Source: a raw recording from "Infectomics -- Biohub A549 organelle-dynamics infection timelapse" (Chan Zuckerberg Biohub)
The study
A collection of live 3D timelapses of A549 human lung adenocarcinoma cells carrying fluorescent organelle reporters, filmed with and without flavivirus on Mantis, a combined label-free and light-sheet microscope. For this marker there are six fields with Zika virus at MOI 5 (well C2) and six uninfected fields (well C1).

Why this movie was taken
It is one of the Zika fields, not chosen for what it shows, and may be uneventful. Top panel: fluorescence, with G3BP1 in green (cytosolic; gathers in stress granules) and an mCherry viral infection sensor in magenta. From general knowledge, not the record, such sensors are anchored in the endoplasmic reticulum and move into the nucleus once the viral protease cuts them. Bottom panel: label-free phase of the same field, one plane. 66 frames, 30 min apart, 3.5 to 36 h after infection, taking the archive's time as that of the first frame; 0.186 µm per pixel. Frames 42 and 44-45 are empty (black). Fluorescence is a projection that may miss part of the cells' depth, at gamma 0.7 and fixed contrast; the brightest parts can saturate. Bleaching, drift and focus are uncorrected. Fields of one well may overlap.

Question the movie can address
How, if at all, do G3BP1 distribution, sensor location and cell appearance change over time in each cell?

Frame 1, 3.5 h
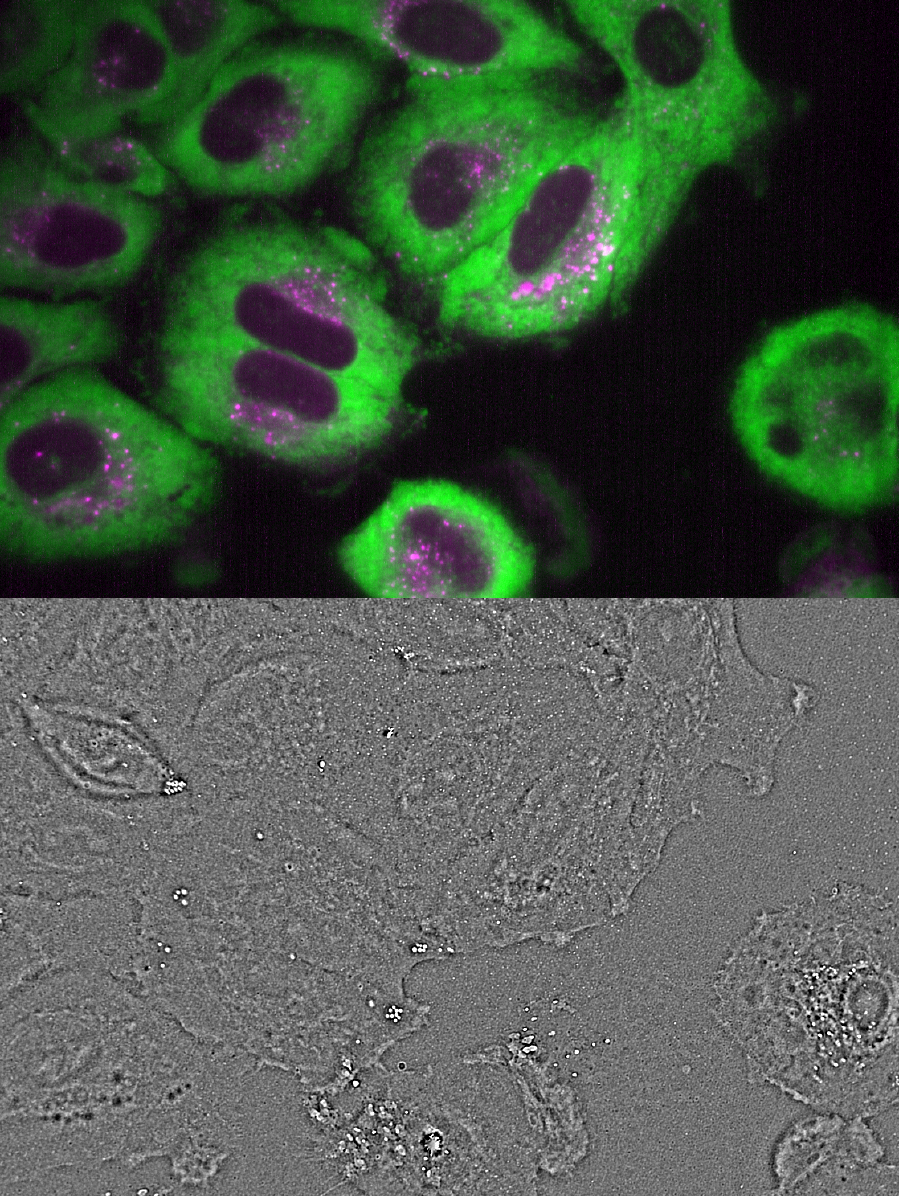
These A549 lung epithelial cells are three and a half hours into exposure to Zika virus, and their translation machinery shows no sign of alarm. G3BP1, an RNA-binding protein, fills the cytosol smoothly and is kept out of the nuclei, with no stress granules visible. When stress kinases such as PKR stall translation initiation, G3BP1 normally condenses with the released mRNA into granules; in other studies, Zika and related flaviviruses often suppress this response (PMC6613768), so infection need not produce them.

The sensor reports a different step. Zika RNA is translated at the endoplasmic reticulum into a polyprotein, which the viral NS2B-NS3 protease cuts; the same protease should free the sensor's mCherry to enter the nucleus. Here the sensor sits mainly in puncta beside the nuclei, most heavily in one cell at the sheet's edge. These are probably lysosomes or aggregates holding mCherry rather than the ER network itself. The nuclei carry only a faint, even haze, which serves as the baseline, so no cell shows clear protease activity yet, as expected this early.

Most cells are flat and spread in a sheet. Two are pressed so tightly together that their elongated nuclei lie parallel, each with its own sensor cluster on its outer side, as in a sister pair. The isolated cell beyond the gap already has granular, vacuole-like contents, whose cause cannot be told from one frame.

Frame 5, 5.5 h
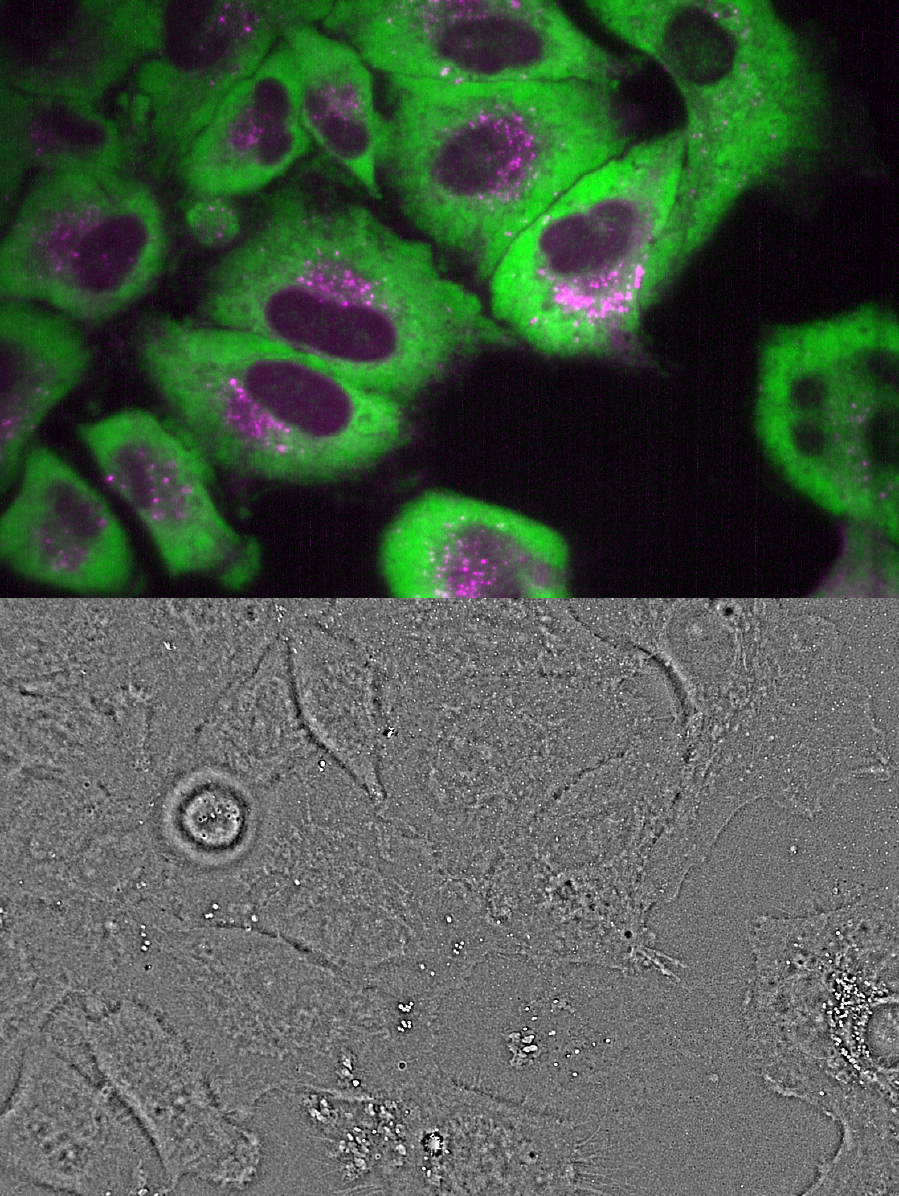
Two cells complete mitosis, so early exposure has not stopped the cell cycle here. The upper cell rounds up by 4.5 h, and G3BP1 spreads through the former nuclear area as the envelope breaks down. It is dividing, with an irregular blebbing surface, at 5.0 h, and its two daughters are flattening by 5.5 h. The lower-left cell follows about half an hour later. Nuclei re-form and exclude G3BP1 again, while sensor puncta are shared between the daughters. No stress granules appear, and nuclear mCherry stays near baseline, so there is still no sign of protease cleavage.

The small spindle-shaped cell instead shrinks to a granular sphere. It may be dying, or it may only have lost its adhesions and rounded up; nothing here singles out Zika as the cause. At the sheet's edge, one nucleus becomes indented beside its sensor-rich cluster. Zika is known to bend nuclei around its replication sites, but uninfected cells of this experiment also have nuclei indented beside their sensor clusters, so ordinary crowding by organelles is enough to explain it.

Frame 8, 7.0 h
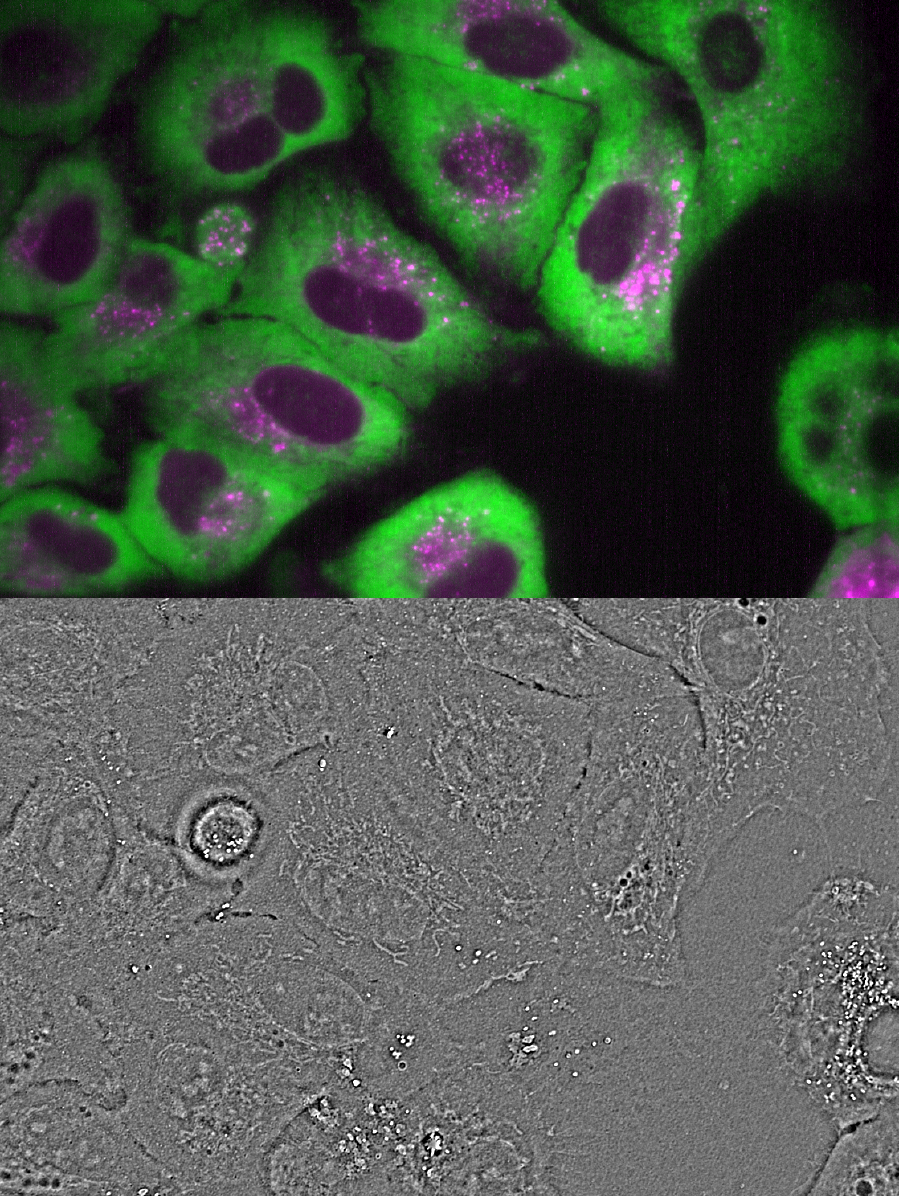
The infected field is still doing ordinary post-mitotic and migratory work, with no stress or protease response. The upper pair of daughters round up against each other at 6.0 h, and by 7.0 h their two nuclei lie side by side in what looks like one shared cytoplasm. Their furrow may have regressed, leaving a binucleate cell, though tightly overlapping sisters would look similar in projection. The lower-left daughters instead stay separate, and in one the sensor puncta gather into a cluster that dents its nucleus, as lysosomes normally regroup near the centrosome after division.

The edge cell's nucleus has lost its earlier indentation and is a smooth oval, which favours passing crowding over lasting viral remodelling. The puncta over the central cell's nucleus probably lie above it, since its nuclear haze is unchanged. G3BP1 remains diffuse in intact cells.

The shrunken sphere shows brighter sensor puncta, perhaps because its rounded, thicker body now stacks them into a small area. A cell strongly positive for mCherry enters at the lower-right edge, too little visible to place its signal.

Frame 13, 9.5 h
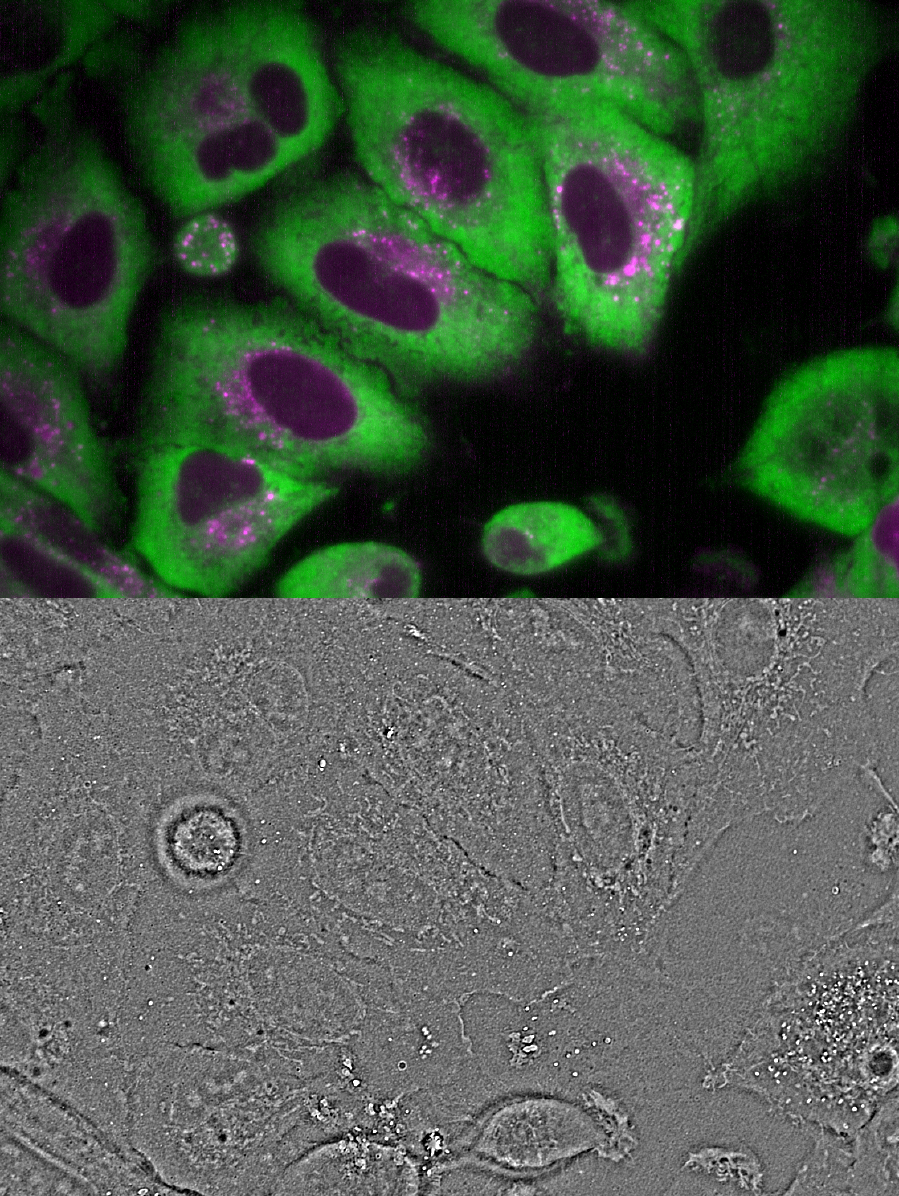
The sheet keeps proliferating, with no stress granules in its intact cells. The cell at the lower edge of the gap stays spread until 8.5 h, then rounds up by 9.0 h, with chromosomes aligned as a bar that excludes G3BP1. By 9.5 h its daughters are well apart, the one in the gap extending a ruffled or blebbing margin on the side away from its sister. Sensor puncta lay mostly on one side of the plate, and few are visible yet in this daughter, though one frame cannot show how they were shared.

The strongly mCherry-positive cell at the lower-right edge now gives the first candidate for sensor cleavage. Its signal fills a smooth, rounded compartment beside G3BP1-rich cytoplasm, probably a nucleus. The cell is cut off, so dense perinuclear sensor is not excluded. Elsewhere nuclei stay near baseline.

The upper daughters' nuclei still share one spreading cytoplasm, strengthening the case for furrow regression. The central nucleus loses and regains its indentation beside the sensor cluster, suggesting shifting organelle pressure. In the granular cell, the large vacuole disappears from view by 8.5 h, perhaps by shrinking or leaving the focal plane.

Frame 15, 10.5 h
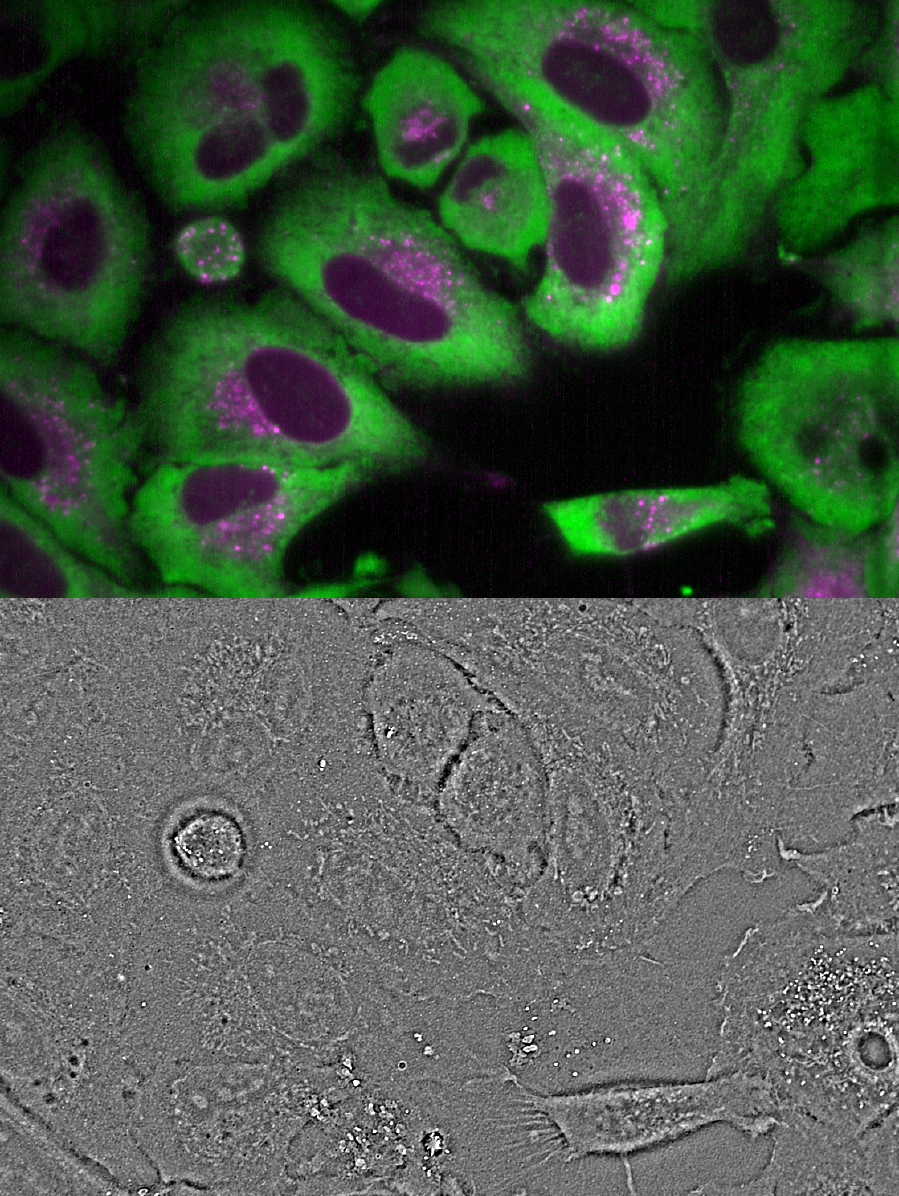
The sheet is still cycling: a third spread cell, in the upper centre, passes from an intact interphase nucleus at 9.5 h to a metaphase-like plate at 10.0 h and two separate daughters at 10.5 h. G3BP1 enters the former nuclear area around the chromosomes, then is excluded again as nuclei re-form. Sensor puncta lay on both sides of the plate, and each daughter inherits a cluster, larger in the upper one.

The daughter in the gap re-spreads and migrates toward the granular cell behind its ruffled leading edge, leaving retraction fibres behind. Sensor puncta are now plain beside its nucleus, so it received a share at division.

The cleavage candidate has largely left the field; the patchy mCherry near its former position cannot be assigned to a nucleus, so cleavage remains unconfirmed. Other nuclei stay near baseline, and G3BP1 stays diffuse in intact cells. The granular cell again shows a round, G3BP1-excluding vacuole, so its earlier loss may have been a focal-plane effect or vacuole turnover.

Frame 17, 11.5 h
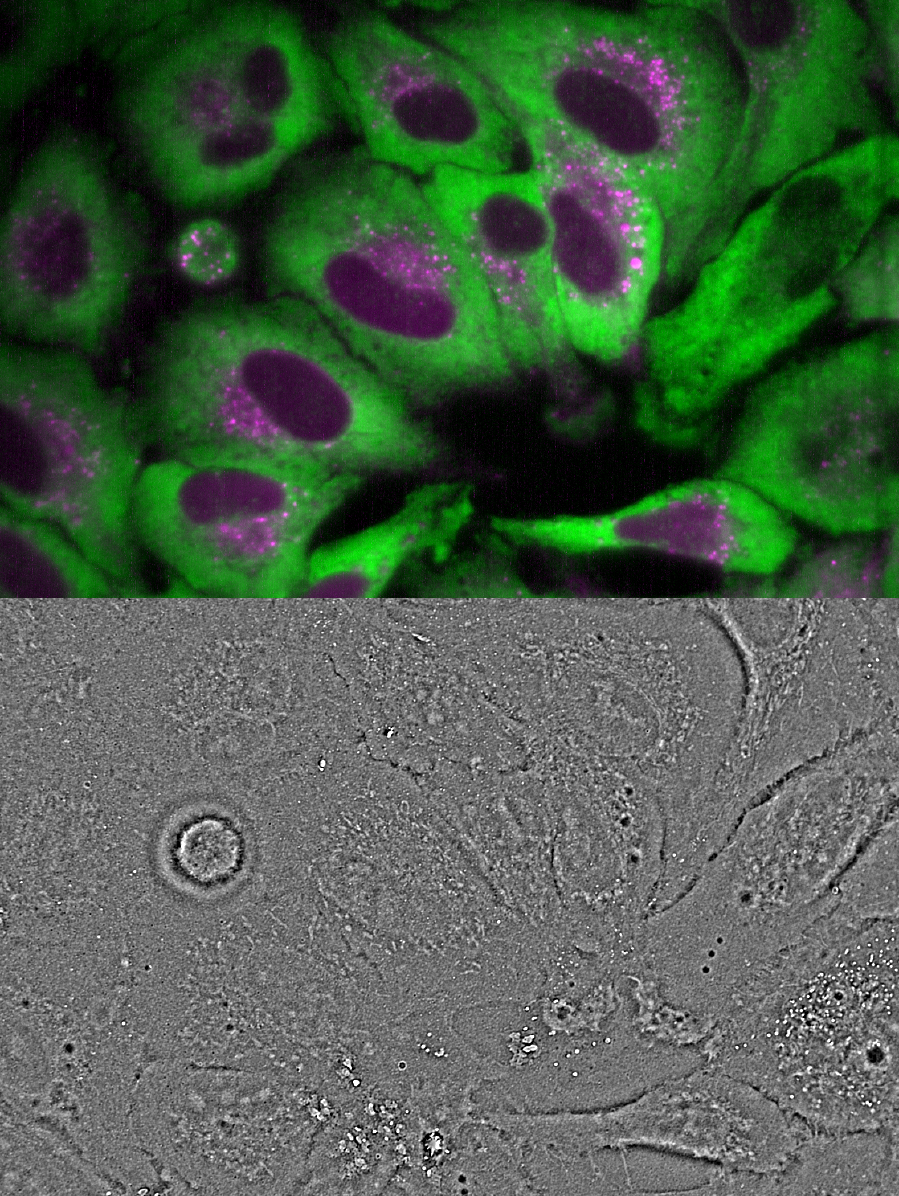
The newest daughters finish leaving mitosis and rejoin the sheet. Within an hour both upper-centre cells flatten, their nuclei enlarge into smooth ovals that exclude G3BP1, and sensor puncta regroup beside them, consistent with adhesions and microtubule-based organelle positioning being restored.

Cells are also invading the gap. A cell with bright G3BP1 and almost no sensor signal extends from the upper right behind a ruffling front, probably driven by branched actin. The gap daughter elongates toward the granular cell, drawing out a thin tail, while another cell, possibly its sister, reaches in from the lower edge.

The gap daughter's nucleus becomes more clearly mCherry-positive by 11.0 h and holds that level. Nuclear re-import after mitosis or overlying sensor could explain this as well as viral cleavage, so it is only worth following. The granular cell's vacuole shrinks again, favouring turnover, though focus could contribute. G3BP1 forms no stress granules.

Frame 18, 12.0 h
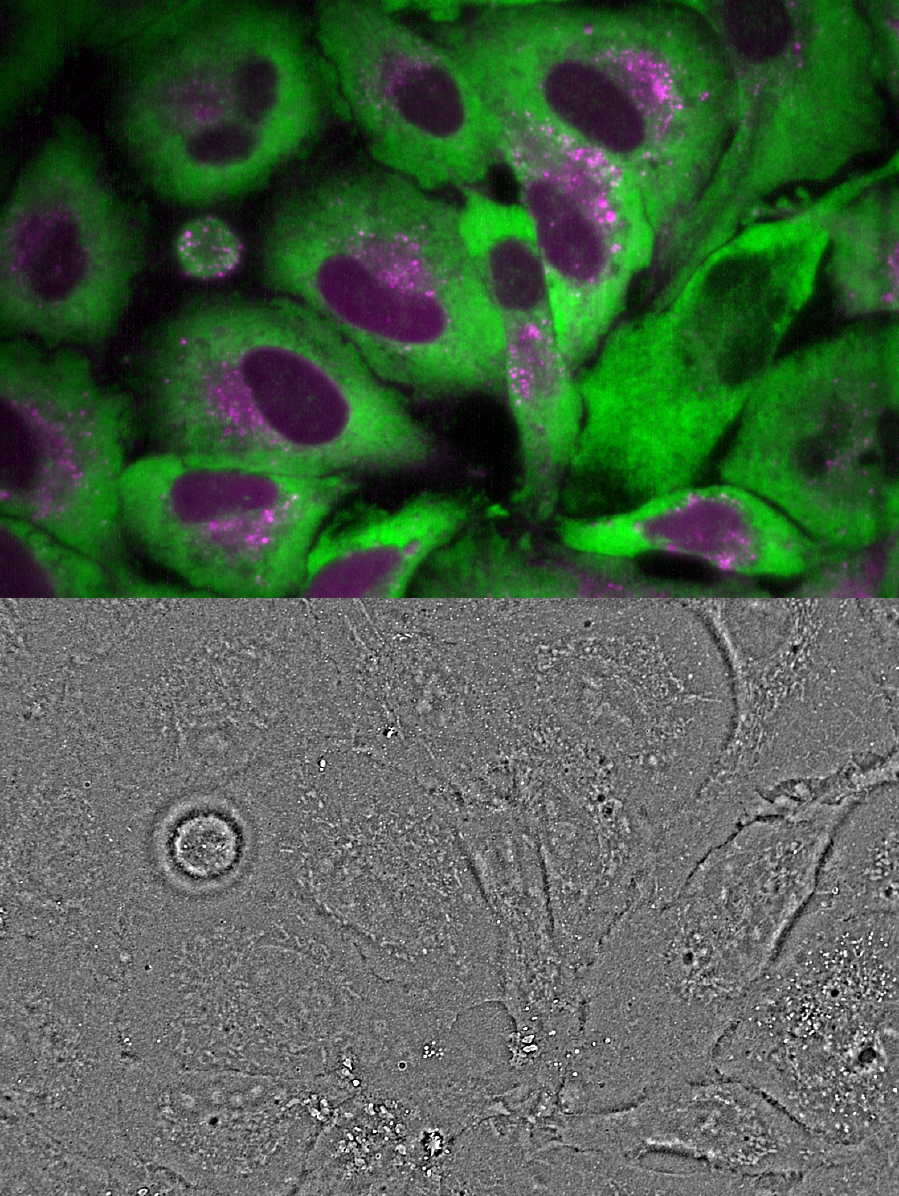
Neighbouring cells are now closing the gap by migration. The sensor-poor invader spreads from a narrow, ruffled front into a broad sheet of G3BP1-rich cytoplasm that nearly reaches the gap daughter. The lower of the two upper-centre daughters, born only about an hour and a half ago and now the small central cell, stretches into a column pointing into the gap. Its rear pulls in, its nucleus narrows to an oval and trails, and its sensor puncta line up ahead of it. This nucleus-behind arrangement is common in migrating cells, where actomyosin and microtubules set organelle positions. The faint ruffle seen in the gap at 11.5 h was probably this cell's leading edge.

The gap daughter shortens its tail, as expected when rear adhesions release and myosin contracts. Its nucleus keeps its raised mCherry without a clear further rise, so cleavage is still unproven. The invader's nucleus shows almost no mCherry, but it carries so little sensor that it may not be able to report infection.

G3BP1 stays diffuse even in these strongly deforming cells.

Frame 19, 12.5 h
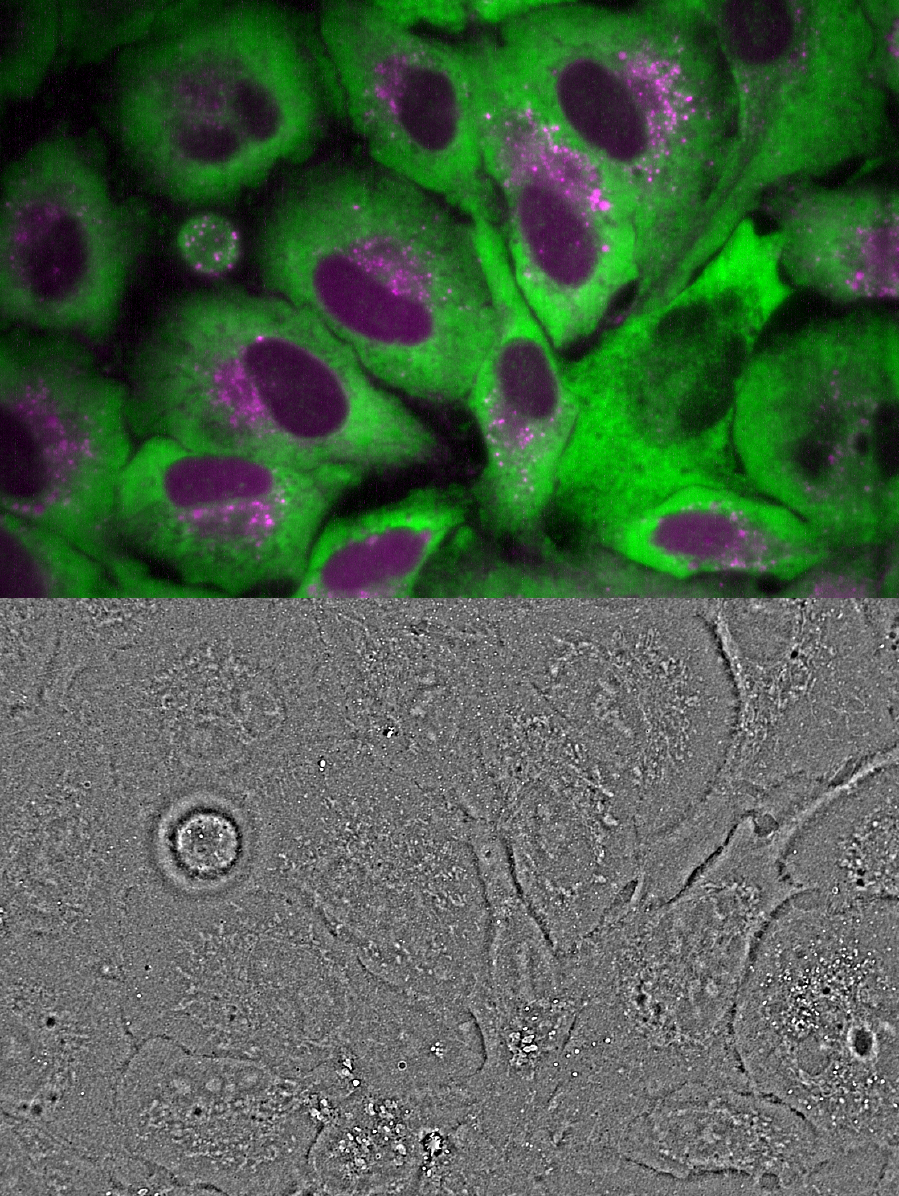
The central migrating cell now brings its nucleus into the gap. While its front stays near the gap's lower border, the nucleus advances by more than its own length, roughly 20 µm in 30 min, closing on the sensor puncta that still lie ahead of it. The cell's rear thins into a G3BP1-rich tail squeezed between neighbours. Actomyosin contraction behind the nucleus, or pulling from the front, could drive this move.

The sensor-poor invader does the same: its long rear arm retracts to a short, concave-edged stub as its broad body presses against the central cell and gap daughter, nearly sealing the gap between them.

The gap daughter loses its pointed process and becomes a compact oval. Its nuclear mCherry stays raised, and its possible sister at the lower edge has a similarly bright nucleus, so shared inheritance or thicker nuclei remain as plausible as cleavage. The granular cell's vacuole enlarges again. G3BP1 still forms no stress granules.

